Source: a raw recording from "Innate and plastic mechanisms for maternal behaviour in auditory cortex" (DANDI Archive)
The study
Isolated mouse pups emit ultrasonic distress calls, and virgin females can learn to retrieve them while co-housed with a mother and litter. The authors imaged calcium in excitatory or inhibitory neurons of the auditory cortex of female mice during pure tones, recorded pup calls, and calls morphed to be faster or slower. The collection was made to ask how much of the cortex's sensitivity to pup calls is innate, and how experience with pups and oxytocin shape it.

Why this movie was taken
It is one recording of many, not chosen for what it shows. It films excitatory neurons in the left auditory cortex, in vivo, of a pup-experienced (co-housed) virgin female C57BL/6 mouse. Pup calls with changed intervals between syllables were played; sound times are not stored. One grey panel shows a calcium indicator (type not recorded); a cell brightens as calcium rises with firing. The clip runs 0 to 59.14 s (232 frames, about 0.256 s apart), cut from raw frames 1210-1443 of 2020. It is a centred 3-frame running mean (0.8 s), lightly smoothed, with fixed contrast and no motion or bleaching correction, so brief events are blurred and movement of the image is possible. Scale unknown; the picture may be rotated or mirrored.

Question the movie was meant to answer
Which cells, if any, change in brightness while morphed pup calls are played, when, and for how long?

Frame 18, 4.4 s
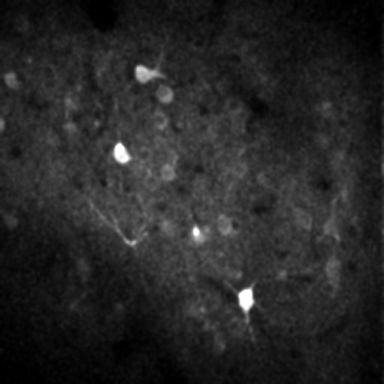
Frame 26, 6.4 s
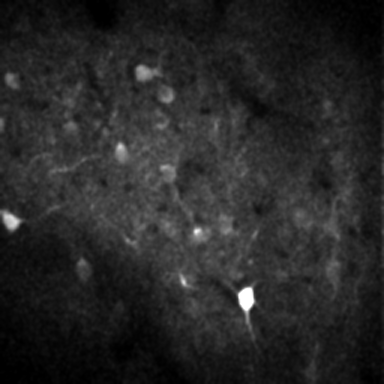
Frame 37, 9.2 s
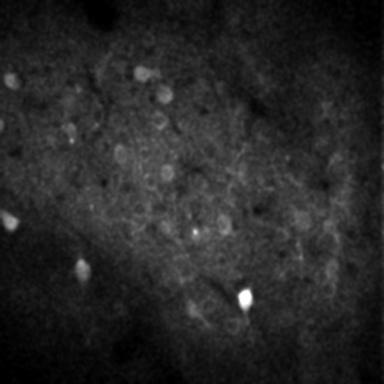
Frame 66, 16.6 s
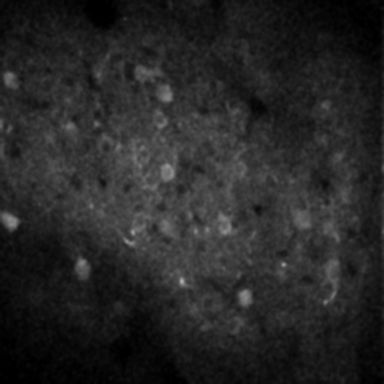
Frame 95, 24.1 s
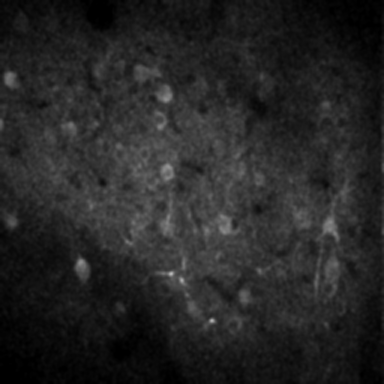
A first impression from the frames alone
A multi-cell sequence near the start seems to recur near the end, about five 10.24 s cycles later. Seen: near 3.6-4.4 s the central neuron and the filled neuron beside the vessel flare together. A V-shaped process appears at 4.4 s, the margin neuron and winding process follow at about 5.1-6.7 s, and the tissue-edge neuron rises at 7.7 s. At the end the central and filled neurons rise together at 54.8 s, the margin neuron and winding process follow at 56.3-57.1 s with a process at the same edge site, and the tissue-edge neuron rises at 58.6 s. The lags between matching onsets are about 51 s, close to 5 x 10.24 s. The notes describe each part but do not link the two passages. Inference: the same call variant may have been played on both trials and driven the same ordered subset, or the cortex may re-express an internal sequence. Against it: the neuron below the edge fired only in the first passage and the flank pyramidal cell only in the second, the compact body led the first passage but joined the second, the central neuron also fired at 38 and 46 s, and the pattern was found after the fact.

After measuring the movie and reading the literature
Apparent repeat of firing sequence is not established
Three auditory-cortex cells, with a fourth weakly, lit up in the same order twice about 51 seconds apart, but shuffled data give matches this good 6 to 36% of the time, and no such match was seen in two other one-minute clips of the same cells.

First, what could not be tested: sound times are absent and only 59 s of each recording was available, so neither a link to a call nor recurrence over the full file can be judged. The tests that could be run do not establish a sequence.

What is seen. These excitatory cells fire only a few times per clip. Near frame 15 the central and filled neurons rise within two frames of each other, the margin neuron about 8 frames later, and the tissue-edge neuron weakly after about 15 more frames from the start. Near frame 216 the first three rise in the same order and the tissue-edge cell rises at 231. Thus 3 of 14 cell bodies clearly repeat, 4 with the weak event, at lags of 198-201 frames. The first reader's timing is right.

What weakens it. The winding process follows the margin cell. The V process matches better at frames 64, 78 and 89 than at either late frame. The compact cell changes place, the below-edge cell drops out, a flank cell joins, and central also fires at 148 and 180. Overlap of members is P = 0.06-0.17.

Is it beyond chance? Shifted cells give as good a window pair in 28-36% of surrogates; template matching gives p 0.34 one way and 0.061 the other. Restricted to lag 200, p is 0.02-0.10, but the lag was chosen after seeing the data.

Do the same cells do it again? Two other EV06 clips show the same field. In 0 of 2 does it recur: at most 2 of 4 core cells fall in order, and template scores are ordinary (p 0.34-0.86). Planted copies show that this test finds close repeats nearly always, but repeats as loose as this one in only 5-41% of cases. It argues against a stereotyped sequence, not against a loose one.

Why it stays open. Recording length and session name suggest 50 trials of 40 frames and five variants (inference). EV35 alone of six movies has a 40-frame background rhythm, with its two largest pulses 200 frames apart. The main movie shows no significant 40-frame locking, and pooling six gives p 0.11.

Conclusion. Seen: one partial, similarly ordered co-activation about 51 s apart. Untested: its cause. My judgement: chance 60%, same sound 25%, common state 10%, internal sequence 5%. Recurring sound-specific subsets are already known in awake auditory cortex (PMC9534770). The source paper could not be opened.

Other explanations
1) The same call variant on a fixed five-variant cycle of 40-frame trials drives the same subset (about 25%). UNTESTED as cause: no sound times. For: 2020 = 20 + 50 x 40, and the session name lists five values (five variants is inference). In 1 of 6 movies (EV35) the background has a 40-frame rhythm (best fold; block-shuffle p 0.005, uncorrected for six movies), and its two highest peaks are 200 frames apart (0.084, 0.105 against 0.036-0.063). Against: 5 of 6 movies show no such background rhythm (p 0.24-0.81); in the main movie background p is 0.24, cells p 0.18 and somatic onsets p about 0.42; pooled over six movies p 0.11. Mixed: cell phase locking is nominally significant in 2 other movies (rec_15980468 p 0.016, rec_15980733 p 0.020, uncorrected), at different phases (24 and 14). In EV35 the background peaks at raw phase 2, while the main passages start near phase 24-25. Positions predicted by a 200-frame cycle score 0.04 and 0.20 in rec_15980470; in rec_15980468 0.20 and 0.44 (the last in the top 2% of starts, but below the null median for a movie maximum, and another stimulus set).
2) Internally generated, re-expressed sequence (about 5%): untested in the full file; 0 of 2 same-field clips, and co-activity structure is not shared (correlations -0.12, 0.02, -0.12).
3) Slow common state or movement raising several cells at once (about 10%): +/-10-frame jitter gives p about 0.02 at lag 200 but 0.46-0.54 over all lags, so fine timing is not needed for such a match. No behavioural record.
4) Image motion or splice: rejected.

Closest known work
Nearest: PMC9534770 (Filipchuk 2022; opened in passages): sound-specific assemblies recur over repeats of a sound in awake mouse auditory cortex and differ from ongoing assemblies. Same: two-photon imaging, subset recurrence. Differs: known sound times, 12 trials per sound, no claim about seconds-long order in the passages read. Left as new if the repeat were real: only a roughly 4-s order in a few cells to a pup-call variant, which is unproven here.
PMC2214813 (Hromadka 2008; opened in passages): sparse sound responses in awake rat, typically less than 5% of neurons firing at high rate at any instant; nothing on this repeat. PMC6968873 (opened in passages): spontaneous correlation networks in mouse auditory cortex with a small stable core; no timed sequence match in what I read. PMC8387235 (opened in passages): related maternal study using photometry and single units. PMC13321355 (opened in passages): brain-wide responses to pup calls, cites the source paper. PMC3689151 (abstract listing only): repeated sequences in hippocampal CA3 ex vivo.

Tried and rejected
Could not be run: template matching over all 2020 raw frames, and a test against call tempo (no raw file, no sound times).
Excerpting and averaging: the clip holds only 32 frames of overlap at lag 200, so one pair of passages carries the whole claim and the second is cut off by the clip end. The 3-frame running mean blurs onsets by about a frame and can hide or merge order below that; it cannot create events 200 frames apart. A single plane means out-of-focus processes may mix into regions. Fixed contrast clips bright cells.
Run: drift, splice, clipping; lag similarity in six movies; window scan with two nulls; background folding at 30-50 frames, where main prefers 42 (0.212) over 40 (0.005); template matching with planted positive controls.
Not counted: whole-frame lag-200 correlation 0.73 includes the bright cells; low-variance background gives 0.30, 77th percentile. EV35 (0.85) and naive NV119 (0.71) background lag-200 correlations are higher, but NV119 has no 40-frame rhythm. The trial-pattern table of a check had no working positive control. Trial windows of 18 frames gave main r 0.23-0.31 at lag 200 for starts near 7-15, which reuses the same two passages. Naive NV119 has its top lag at 197 (r 0.26), not significant (p 0.13 at lags 197-203, 0.24 over all lags): near-200 peaks also arise by chance, as the null rises at such lags.
The fixed circular region for the winding process missed frame 25 and was replaced by a shape template.

